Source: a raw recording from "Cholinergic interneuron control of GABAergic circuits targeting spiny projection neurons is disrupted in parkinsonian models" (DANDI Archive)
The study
The authors ask how striatal cholinergic interneurons, which release acetylcholine, act on the GABAergic interneurons that regulate spiny projection neurons, comparing healthy mice with mouse models of Parkinson's disease.

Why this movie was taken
It is one of many repeated trials imaging electrically evoked acetylcholine release in control and Parkinson's-model mice; it was not chosen for what it shows. It is a 280 µm sagittal slice of striatum from a male C57BL/6 Parkinson's-model mouse (keyword: dopamine depletion; method not given), mouse 2, slice 4, field 2, trial 2. Two-photon imaging (920 nm) of GRAB-ACh3.0, a membrane sensor that brightens when it binds extracellular acetylcholine. Left: fluorescence, fixed linear contrast. Right: dF/F against the 3 s before the pulse, from -20% (black) to +150% (white). The field is a disc 50 µm across; black corners and the central dot are unscanned. The clip runs 0 to 12.18 s, 238 frames, about 51 ms apart. A single electrical pulse is logged at 4.95 s, from a bipolar electrode outside the field. Frames are smoothed over 3 frames and in space, more strongly on the right, which blurs timing and fine detail. Flicker is photon noise; motion and bleaching are uncorrected. Any drug present is not stated. No structures are labelled.

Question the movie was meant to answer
Does the acetylcholine signal change around a single electrical pulse in this field, and if so when, where, how much and for how long?

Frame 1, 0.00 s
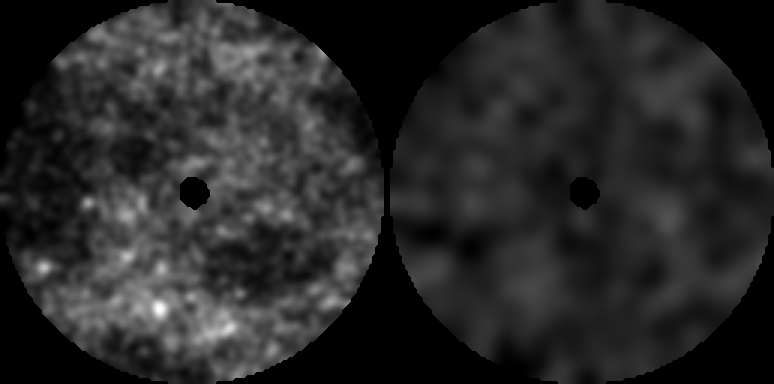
Striatal neuropil is at rest here, about 5 s before the pulse. Its acetylcholine comes mainly from cholinergic interneurons, a percent or two of striatal neurons whose axons branch so densely that nearly every spiny projection neuron and GABAergic interneuron lies within reach. These cells are known to fire spontaneously in slices, so some acetylcholine is probably present already, held low by acetylcholinesterase and by muscarinic autoreceptors on the terminals. Dopamine normally restrains them through D2 receptors, and its loss could alter both release and its control; the M4 autoreceptors on these cells are reported to be reduced after dopamine lesions [PMC11578179].

GRAB-ACh3.0 sits in the membrane and reports the transmitter outside it. Its mottled fluorescence fits a mesh of fine sensor-bearing processes too thin to resolve. The darker patches, from a 14 µm oval to an area more than 20 µm long at one edge, are probably cell bodies or fibre bundles with little sensor membrane. Bright spots may mean more membrane or more sensor there, not more acetylcholine.

The dF/F map sits about 6% above zero, evenly across the field, and its faint patches are no stronger than expected from photon noise, so no release event is evident. The coming pulse should excite cholinergic axons directly, testing how much acetylcholine they release and how quickly it is cleared.

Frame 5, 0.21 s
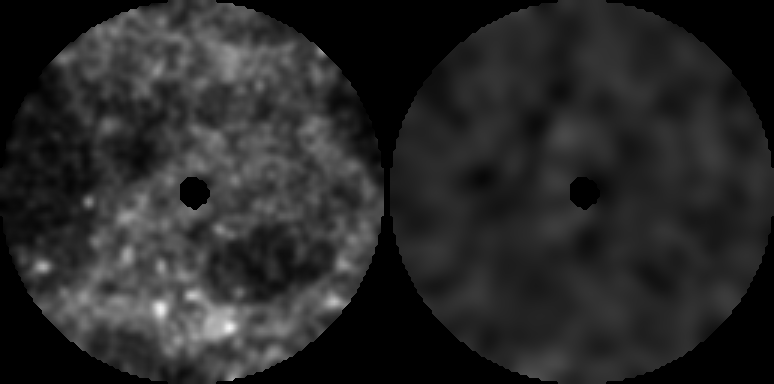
The neuropil stays at rest, and no acetylcholine release event is visible over these 0.2 s. Weak rises and dips in dF/F change place from one frame to the next without growing or spreading, as photon noise would. Because dF/F is measured against the 3 s just before the pulse, the even excess of about 6% this early means that the sensor is slightly brighter now than it will be then. Such a uniform difference is more likely bleaching of the sensor under the laser than a change in resting acetylcholine, though the frames alone cannot exclude a falling tone.

This does not mean the cholinergic interneurons are silent. Tonic firing, if present, could hold a steady low level that is already part of the baseline, and brief release from single varicosities could be lost in the noise and smoothing.

The sensor-poor oval below the centre, about 14 by 9 µm, keeps its place and has a clearer border. Its size would suit a spiny projection neuron's cell body surrounded by sensor-bearing neuropil, though a small fibre bundle remains possible.

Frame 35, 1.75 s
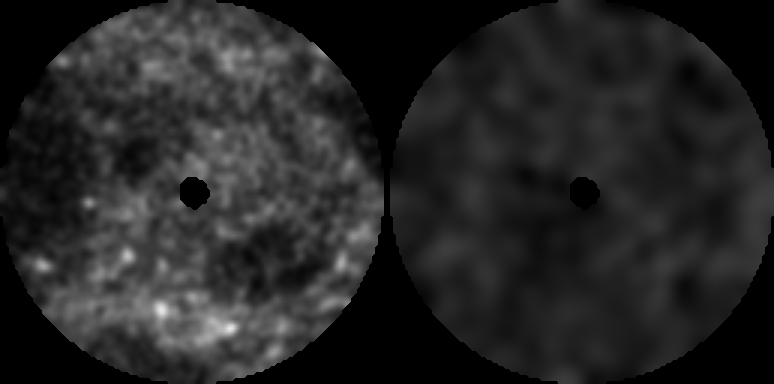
The resting neuropil shows no wave or lasting local rise in acetylcholine through another 1.5 s. Its average signal slips from about +6% to +1% dF/F, gradually and across the whole field, which fits sensor bleaching better than a fall in acetylcholine. The brightest dF/F patch, at about 1 s near the edge of the field, is absent about a quarter of a second before and after. It lies in the large sensor-poor area, where few photons make dF/F unreliable, so it is not evidence of release.

Cholinergic interneurons in slices typically fire a few spikes per second, so active cells would probably have fired several times in this interval. If their axons cross this field, the absence of any transient suggests that their spikes are not synchronised enough to raise acetylcholine visibly across 50 µm. Cholinesterase may also clear each small release before it adds up. Silent cells would look the same, so the frames cannot tell these apart.

The sensor-poor oval stays in place, arguing against large tissue drift, but its border sharpens and blurs with the noise, so the clearer border noted earlier was not a real change.

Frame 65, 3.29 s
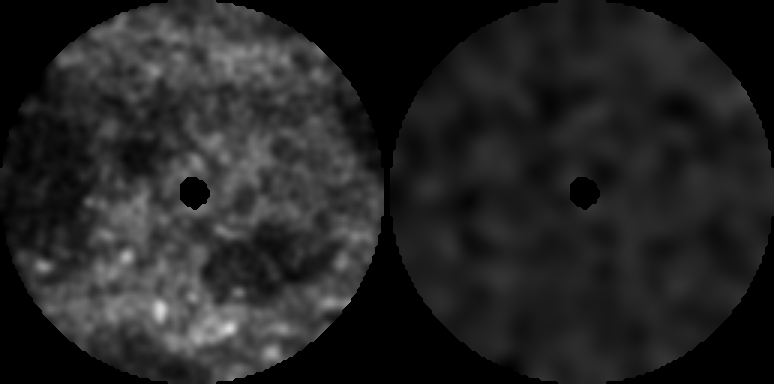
The striatal neuropil remains at rest, with no acetylcholine rise that spreads or lasts. The strongest dF/F patch, beside the sensor-poor oval at 2.26 s, is absent in the frames shown about a quarter of a second earlier and later. A brief local release cannot be excluded, but the patch is no stronger than the noise elsewhere.

Nearly all of this interval lies inside the 3 s baseline window, so an average dF/F near zero is now partly built in; only departures from that average are informative. None recurs at a fixed place, so there is no sign of a release site that fires repeatedly and strongly enough to stand out. Any tonic acetylcholine is therefore probably steady at this scale, with release and cholinesterase breakdown in balance, although silent axons would still fit.

The sensor-rich spots and the oval keep their places, so a later rise across the field could not easily be blamed on drift already under way.

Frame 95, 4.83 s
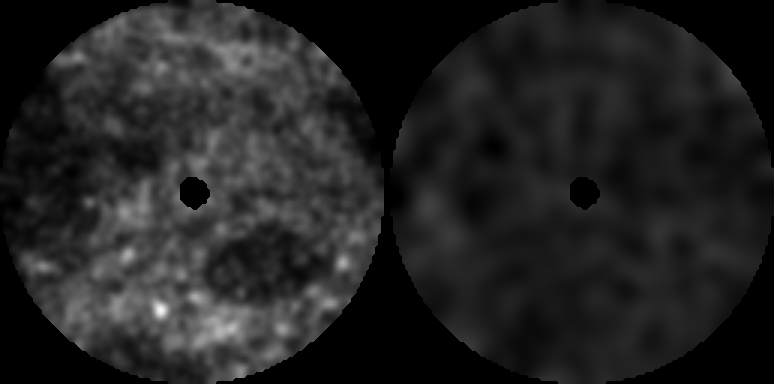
The striatal neuropil stays at rest right up to the pulse, now about 0.12 s away, and no acetylcholine rise precedes it. The three-frame smoothing does not yet reach the pulse, so this is still a true pre-stimulus state.

The strongest dF/F departures, brief dips and a faint rise toward the edge, fall mostly in or beside sensor-poor patches. With little sensor membrane there, a few photons make a large fractional change, so these are better read as noise than as acetylcholine falling or rising.

Cholinergic axons therefore meet the pulse without a visible population burst just before it. In other striatal slices, recent release depresses the next release, partly through muscarinic autoreceptors. No large recent event is visible here that would add to this, although ongoing tonic firing could still hold the terminals partly depressed. A field-wide rise after 4.95 s would stand out against this steady state.

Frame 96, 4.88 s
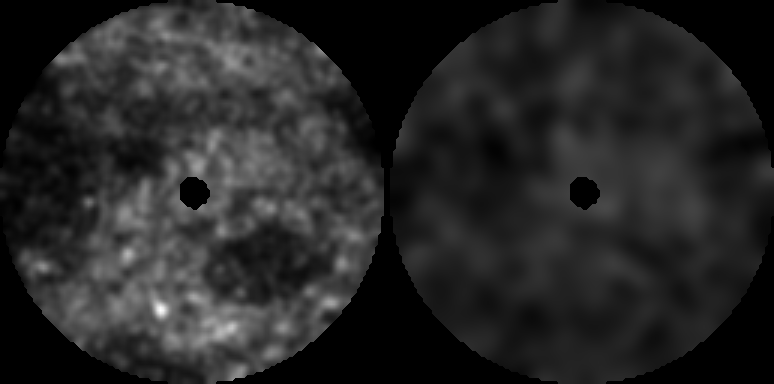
Acetylcholine may be starting to rise in the neuropil around the middle of the field and beside the sensor-poor oval. GRAB-ACh3.0 there reaches about +10 to 20% dF/F over a patch roughly 20 µm across, broader and more coherent than the earlier noise, and the fluorescence also brightens slightly. The outer neuropil stays near baseline.

This frame is labelled about 70 ms before the pulse, but the three-frame smoothing adds the next frame, whose scan probably spans 4.95 s. The brightening is therefore better read as the first evoked release blurred backward than as axons firing spontaneously just beforehand, though a chance fluctuation is not excluded.

The central location need not mark a release hotspot. If the disc is scanned in a spiral from rim to centre, as its unscanned dot might suggest, the middle would be sampled later after the pulse. A spread to the rim in the next frames would support an evoked release across the cholinergic axon mesh.

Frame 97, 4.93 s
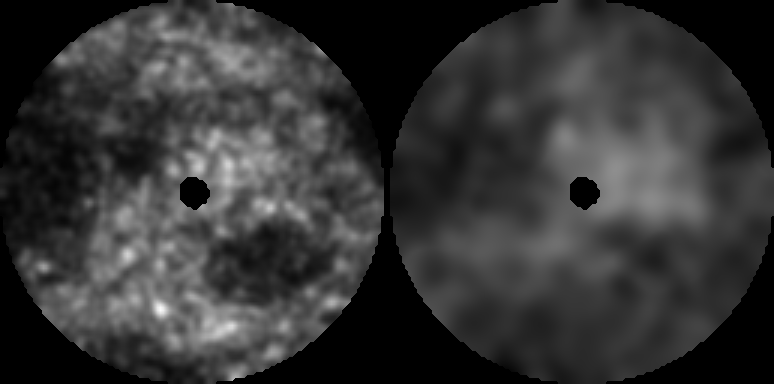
Acetylcholine is now rising across much of the neuropil, which supports reading the faint earlier brightening as evoked release blurred backward by the smoothing. The pulse probably fires cholinergic axons directly; calcium entry at their varicosities then releases transmitter faster than cholinesterase removes it. GRAB-ACh3.0 reaches roughly +50 to 70% dF/F in a patch about 20 µm across beside the centre and bordering the oval. Much of the surrounding neuropil is near +15 to 30%, and the fluorescence itself brightens.

The rise is uneven. The oval and the large sensor-poor area at one edge rise least, to about +8 to 15%; their low sensor and the map's damping of dim regions both lower the figure, so it need not mean that acetylcholine arrives late there. Scan order could favour the centre but would not explain why one side of it is stronger; local differences in recruited axons or sensor could. A spreading wave cannot be inferred yet. Averaging with a pre-pulse frame also means the true rise is probably steeper than it appears.

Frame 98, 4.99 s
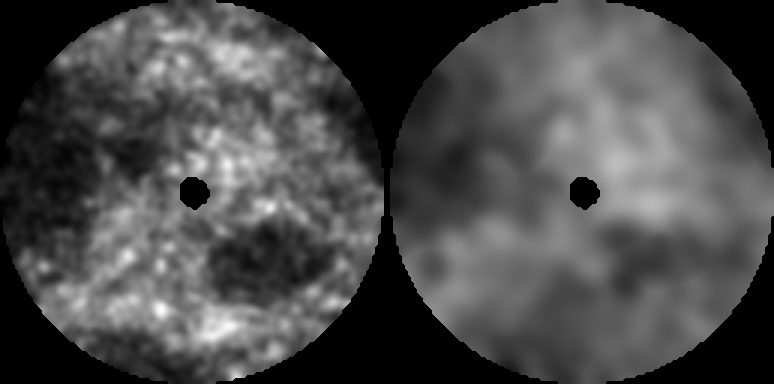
Acetylcholine now rises across nearly all the sensor-bearing neuropil, as expected if the pulse recruited many cholinergic varicosities almost together. GRAB-ACh3.0 reaches roughly +80 to 100% dF/F in patches beside the centre and along the oval's border. Outer neuropil that was near +15% on average has climbed to about +45%, including on the far side of the centre.

This rapid catch-up supports scan order as part of the earlier central lead. Other fields of this dataset, in control and Parkinson's-model slices, also rise from centre to rim over these frames, which a rim-to-centre scan predicts. Diffusion from one central source is a poor explanation: in 50 ms acetylcholine would probably travel only several micrometres. Many local release sites are more likely. The stronger side persists, so local differences in release or sensor remain possible.

The oval and the large sensor-poor area read lower, near +25 to 30%, partly because the map damps dim regions. The peak is not established, because sensor binding and smoothing both lag release.

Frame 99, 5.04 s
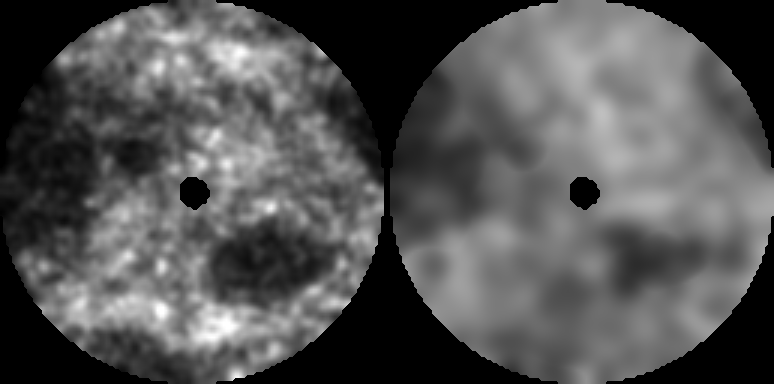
Acetylcholine signal has now levelled off in the neuropil that led the response, while the outer neuropil is still catching up. Neuropil beside the centre averages about +77% dF/F, little changed from +80% a frame earlier, with its brightest patches still near +90 to 100%. The outer neuropil has climbed from about +45% to +65%, and the neuropil as a whole averages about +65%.

The smoothing now probably averages only post-pulse scans, so this levelling suggests the sensor is nearing its peak. Release from a single spike usually lasts milliseconds, so most of it is probably over, with cholinesterase already clearing transmitter while the sensor's slower binding keeps it bright; a review lists a time constant of about 0.1 s for that binding [PMC8069469]. A plateau does not by itself show saturation.

The stronger side stands out less, about +77% against +57% across the centre, so scan order cannot be the whole cause and a local difference in release or sensor remains. The oval and the large sensor-poor area read about +30%, and about +35 to 47% in the undamped fluorescence. Much of their apparent silence is therefore a display effect.

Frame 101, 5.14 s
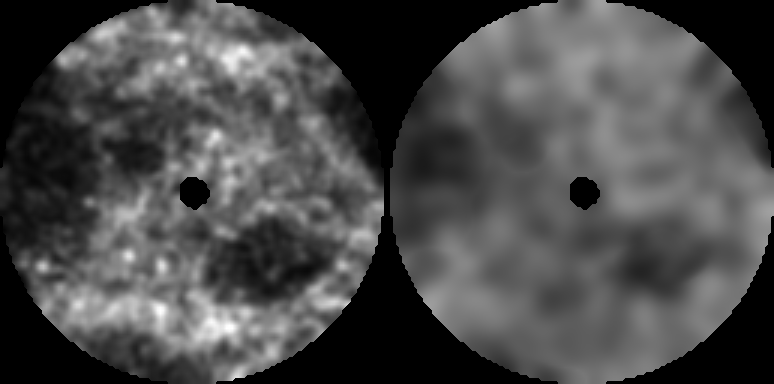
Acetylcholine signal has passed its peak and is starting to fall across the neuropil, so clearance now outweighs any remaining release. GRAB-ACh3.0 beside the centre drops from about +77% dF/F at 5.04 s to +65% at 5.09 s and +56% at 5.14 s. The outer neuropil holds near +63% at 5.09 s before slipping to about +57%. The fluorescence dims too. The average signal therefore peaks about 0.1 s after the pulse.

The outer neuropil begins to fall about one frame after the centre, as it rose about one frame after it, so the lag fits scan order and needs no spread of transmitter. A decline otherwise shared fits local removal throughout the mesh, by cholinesterase and short-range diffusion, better than emptying from one source. The sensor's own unbinding may stretch the signal beyond the life of free acetylcholine, but by how much in this tissue is unknown.

No second rise appears that would suggest further synchronous cholinergic firing. How dopamine depletion shapes this response cannot be judged without control slices.

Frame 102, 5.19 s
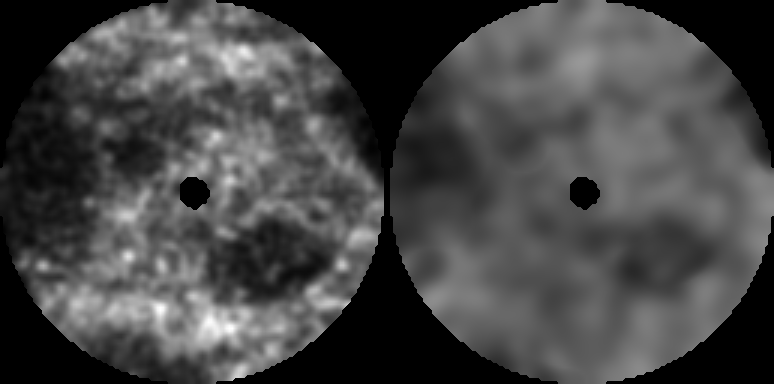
The neuropil keeps losing acetylcholine, and clearance continues throughout the field. GRAB-ACh3.0 beside the centre falls from about +56% to +49% dF/F, and the outer neuropil from about +57% to +50%. One patch toward the rim stays near +75%, but it was also among the strongest at the peak, above +90%. It has fallen almost in proportion, so it shows a larger local response more than longer release.

Bright patches fade where they are, without moving outward or feeding a neighbouring rise. Local breakdown by cholinesterase, helped by short-range dilution, explains this better than a travelling wave. In other striatal slices, a drug that inhibits cholinesterase prolonged the GRAB-ACh3.0 signal after a single pulse [PMC13449880].

Beside the centre, the signal has lost roughly a third of its peak in 0.15 s. A review lists a switch-off time constant of 3.7 s for this sensor [PMC8069469]; such a fast fall shows that this value cannot describe the sensor here. Continued release therefore seems small, although the sensor cannot rule out a weak tail.

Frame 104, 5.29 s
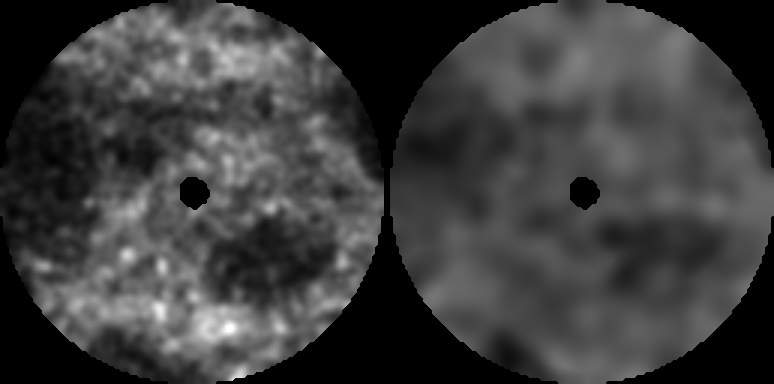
The neuropil is still clearing acetylcholine, with no sign of renewed release. GRAB-ACh3.0 falls from about +47% to +35% dF/F on average across the neuropil, and the fluorescence dims with it. The strong patch toward the rim drops too, from near +75% to about +60%, so nothing suggests prolonged release there.

The drop over this 0.1 s, about 12 percentage points, is slightly smaller than the one before it, but similar as a fraction of what remained, about a quarter. A roughly exponential decay, halving in about 0.25 s, would fit cholinesterase and dilution removing transmitter while the sensor unbinds. The sensor cannot separate these steps, so free acetylcholine may already be much lower than the signal suggests.

The oval sinks to about +13%. Its weaker rise may have been partly light from neuropil above and below a cell body, which would fade along with its surroundings.

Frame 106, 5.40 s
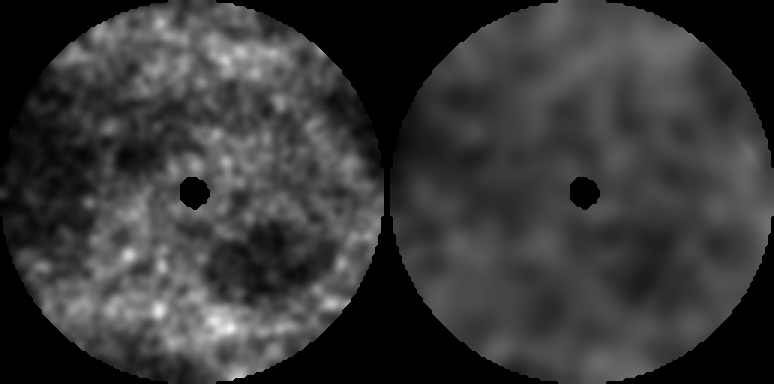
The neuropil is still clearing acetylcholine, now more slowly in absolute terms because less remains. GRAB-ACh3.0 falls from about +35% to +27% dF/F on average over 0.1 s, close to what halving every 0.25 s predicts. This supports a single decay as cholinesterase removes transmitter and the sensor unbinds; no slower tail from continued release has separated from it yet.

Neuropil toward the rim remains higher, averaging about +31%, while the centre is near +23%. The centre led the rise, so a rim-to-centre scan should sample it later in the decay, but a lag of one 51 ms frame would lower it only by about an eighth. The gap is nearer a quarter, so somewhat faster clearance around the centre is possible.

The oval changes little, so its contrast with the neuropil shrinks as the surroundings approach baseline. In other striatal work, nicotinic receptors on GABAergic interneurons respond within milliseconds, so any such drive here probably peaked well before this sensor signal faded.

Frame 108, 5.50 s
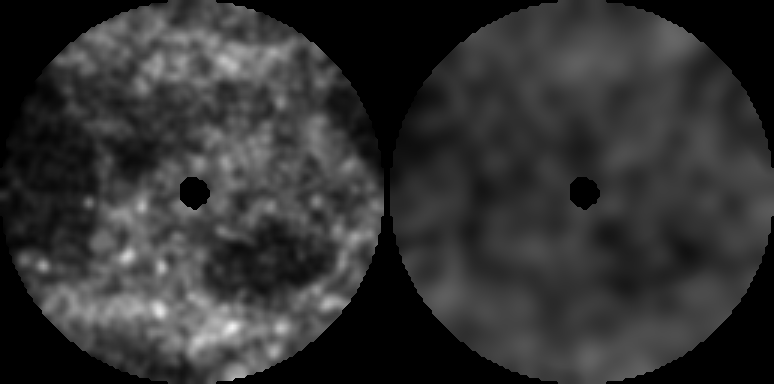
The neuropil keeps clearing acetylcholine, and GRAB-ACh3.0 is moving back toward its resting level. The average falls from about +27% to +20% dF/F in 0.1 s, still close to halving every 0.25 s, so no slow release tail has separated from the decay. The oval and its border are now near baseline.

Neuropil toward the rim stays higher, near +24%, than around the centre, at about +13 to 18%. Scan order within one 51 ms frame should make the centre only about an eighth lower at this decay rate, so it does not explain the whole gap. Local clearance or sensor differences could add to it, and noise contributes in any one frame.

No neuropil region drops convincingly below baseline. If evoked inhibition or autoreceptors paused tonic cholinergic firing, an undershoot might follow, but the fading sensor signal could still hide one now.

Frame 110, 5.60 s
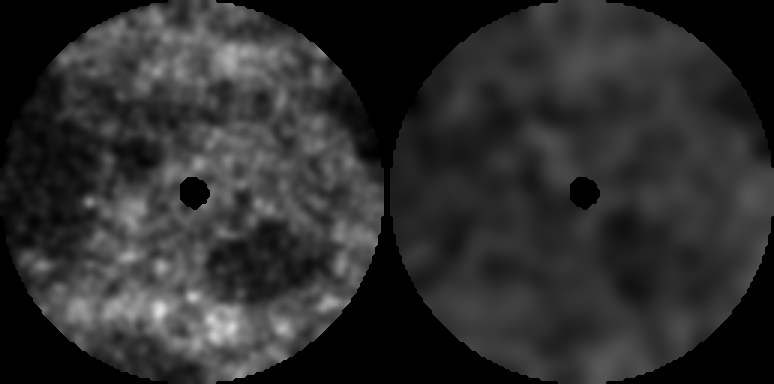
Acetylcholine signal has mostly faded from the neuropil, and GRAB-ACh3.0 is nearing its resting level about 0.65 s after the pulse. The average slips from about +20% to +14% dF/F, roughly a fifth of the peak. The decay still fits halving every 0.25 s or so, with no slower release tail separating from it, although a weak one could no longer be told apart from noise in any single patch.

Some neuropil near the rim stays around +20 to 25%. A narrow streak beside the centre rises to a similar level, but it builds over frames that share data through the smoothing and is no larger than earlier noise, so it is not evidence of new release. On average the rim, near +17%, remains above the centre, near +11%, so regional differences in clearance stay possible.

No broad area falls below baseline, so a pause in tonic cholinergic release is still not evident.

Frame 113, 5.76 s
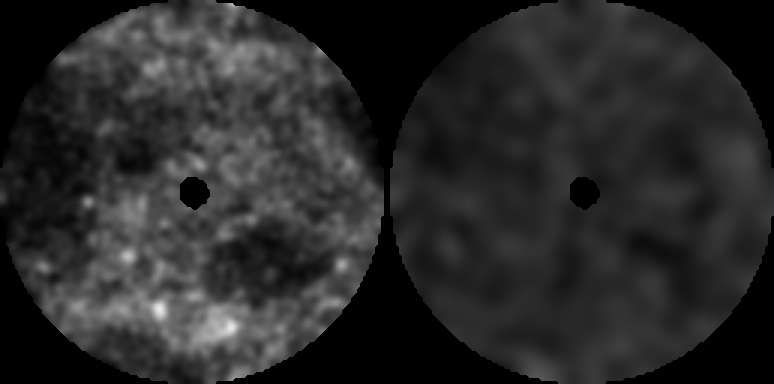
The neuropil has now cleared most of the evoked acetylcholine, and GRAB-ACh3.0 is settling onto its resting level about 0.8 s after the pulse. The average slips from about +14% to +7% dF/F. This is still compatible with halving every 0.25 s, although differences this small no longer test the decay rate well.

The narrow streak beside the centre fades, as expected of noise. Neuropil near one side of the rim stays around +20 to 25%, briefly as an arc parallel to the edge. Its outline changes and it could follow the scan path, so it is weak evidence for lingering acetylcholine; persistence beyond the smoothing would strengthen that case.

A small dip below baseline falls within the sensor-poor oval, where few photons make dF/F unreliable. No broad undershoot appears in the sensor-rich neuropil, so a pause in tonic cholinergic release is not visible, though low resting acetylcholine would leave little room to see one.

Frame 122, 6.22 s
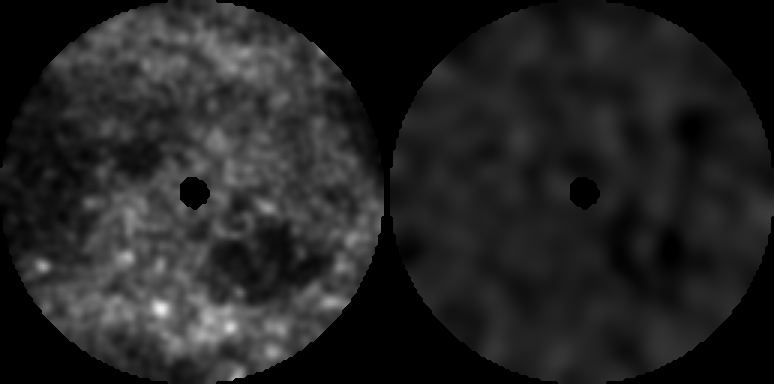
The neuropil has cleared the evoked acetylcholine as far as this sensor can show, with GRAB-ACh3.0 back near its resting level by about 1.1 to 1.3 s after the pulse. Most of the field slips from about +5 to 10% dF/F to within a few percent of zero, and the fluorescence keeps its pre-pulse pattern of sensor-rich spots and sensor-poor patches. Cholinesterase has therefore probably removed the transmitter released by the pulse, and no later synchronous firing has replaced it.

The neuropil near the rim stays slightly raised in patches until about 5.9 s, then fades into the noise. This argues against a lasting pocket of acetylcholine there.

The darkest dips, near −15 to −20%, lie mainly in or beside the oval, with another in the outer neuropil. They are small and change shape, and the last two frames share data through smoothing, so they do not show a pause in tonic release. A weak pause below the noise remains possible.

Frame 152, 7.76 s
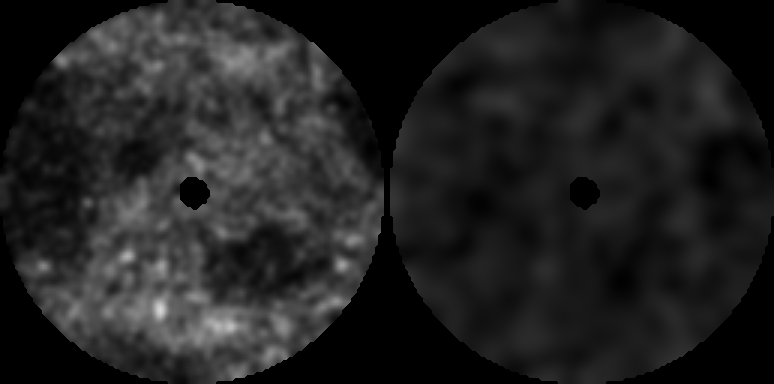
The neuropil stays at its resting level from about 1.3 to 2.8 s after the pulse, with neither a second rise in acetylcholine nor a clear undershoot. GRAB-ACh3.0 remains within a few percent of zero dF/F over most of the field. The dips near the rim at 6.99 s, beside the centre at 7.50 s and in the outer neuropil at 7.76 s each change or vanish by the next frame shown, as noise would.

In other striatal work, cholinergic interneurons often pause after strong synchronous input and may then fire a rebound. Neither is visible here as a field-wide change, although a weak or unsynchronised one would be missed. A shift of a few percent could also come from uncorrected bleaching.

The sensor-rich spots and the oval keep their places, so tissue drift is unlikely to explain the return to baseline. A resting signal does not show that the terminals have recovered: depression of release can outlast clearance, and only another pulse would test it.

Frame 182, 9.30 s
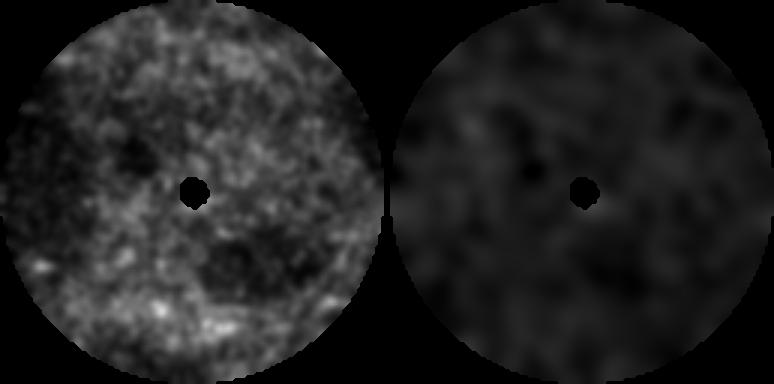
The neuropil stays at its resting level from about 2.8 to 4.35 s after the pulse, with no late acetylcholine release or sustained undershoot. GRAB-ACh3.0 remains within a few percent of zero dF/F over most of the field, so the single pulse seems to have caused one brief transient rather than a lasting change in ambient acetylcholine. Any tonic release and cholinesterase breakdown are probably balanced much as before, although silent axons would look the same.

Dips recur around the small sensor-poor patch near the centre, but they shift by several micrometres, and few photons there make dF/F unreliable. A faint rise beside the centre at 9.30 s is no larger than earlier noise.

In other striatal work, muscarinic autoreceptors can depress cholinergic release well after acetylcholine is cleared. The steady signal shows no sustained drop in resting acetylcholine, but it cannot tell whether the terminals would answer a second pulse fully.

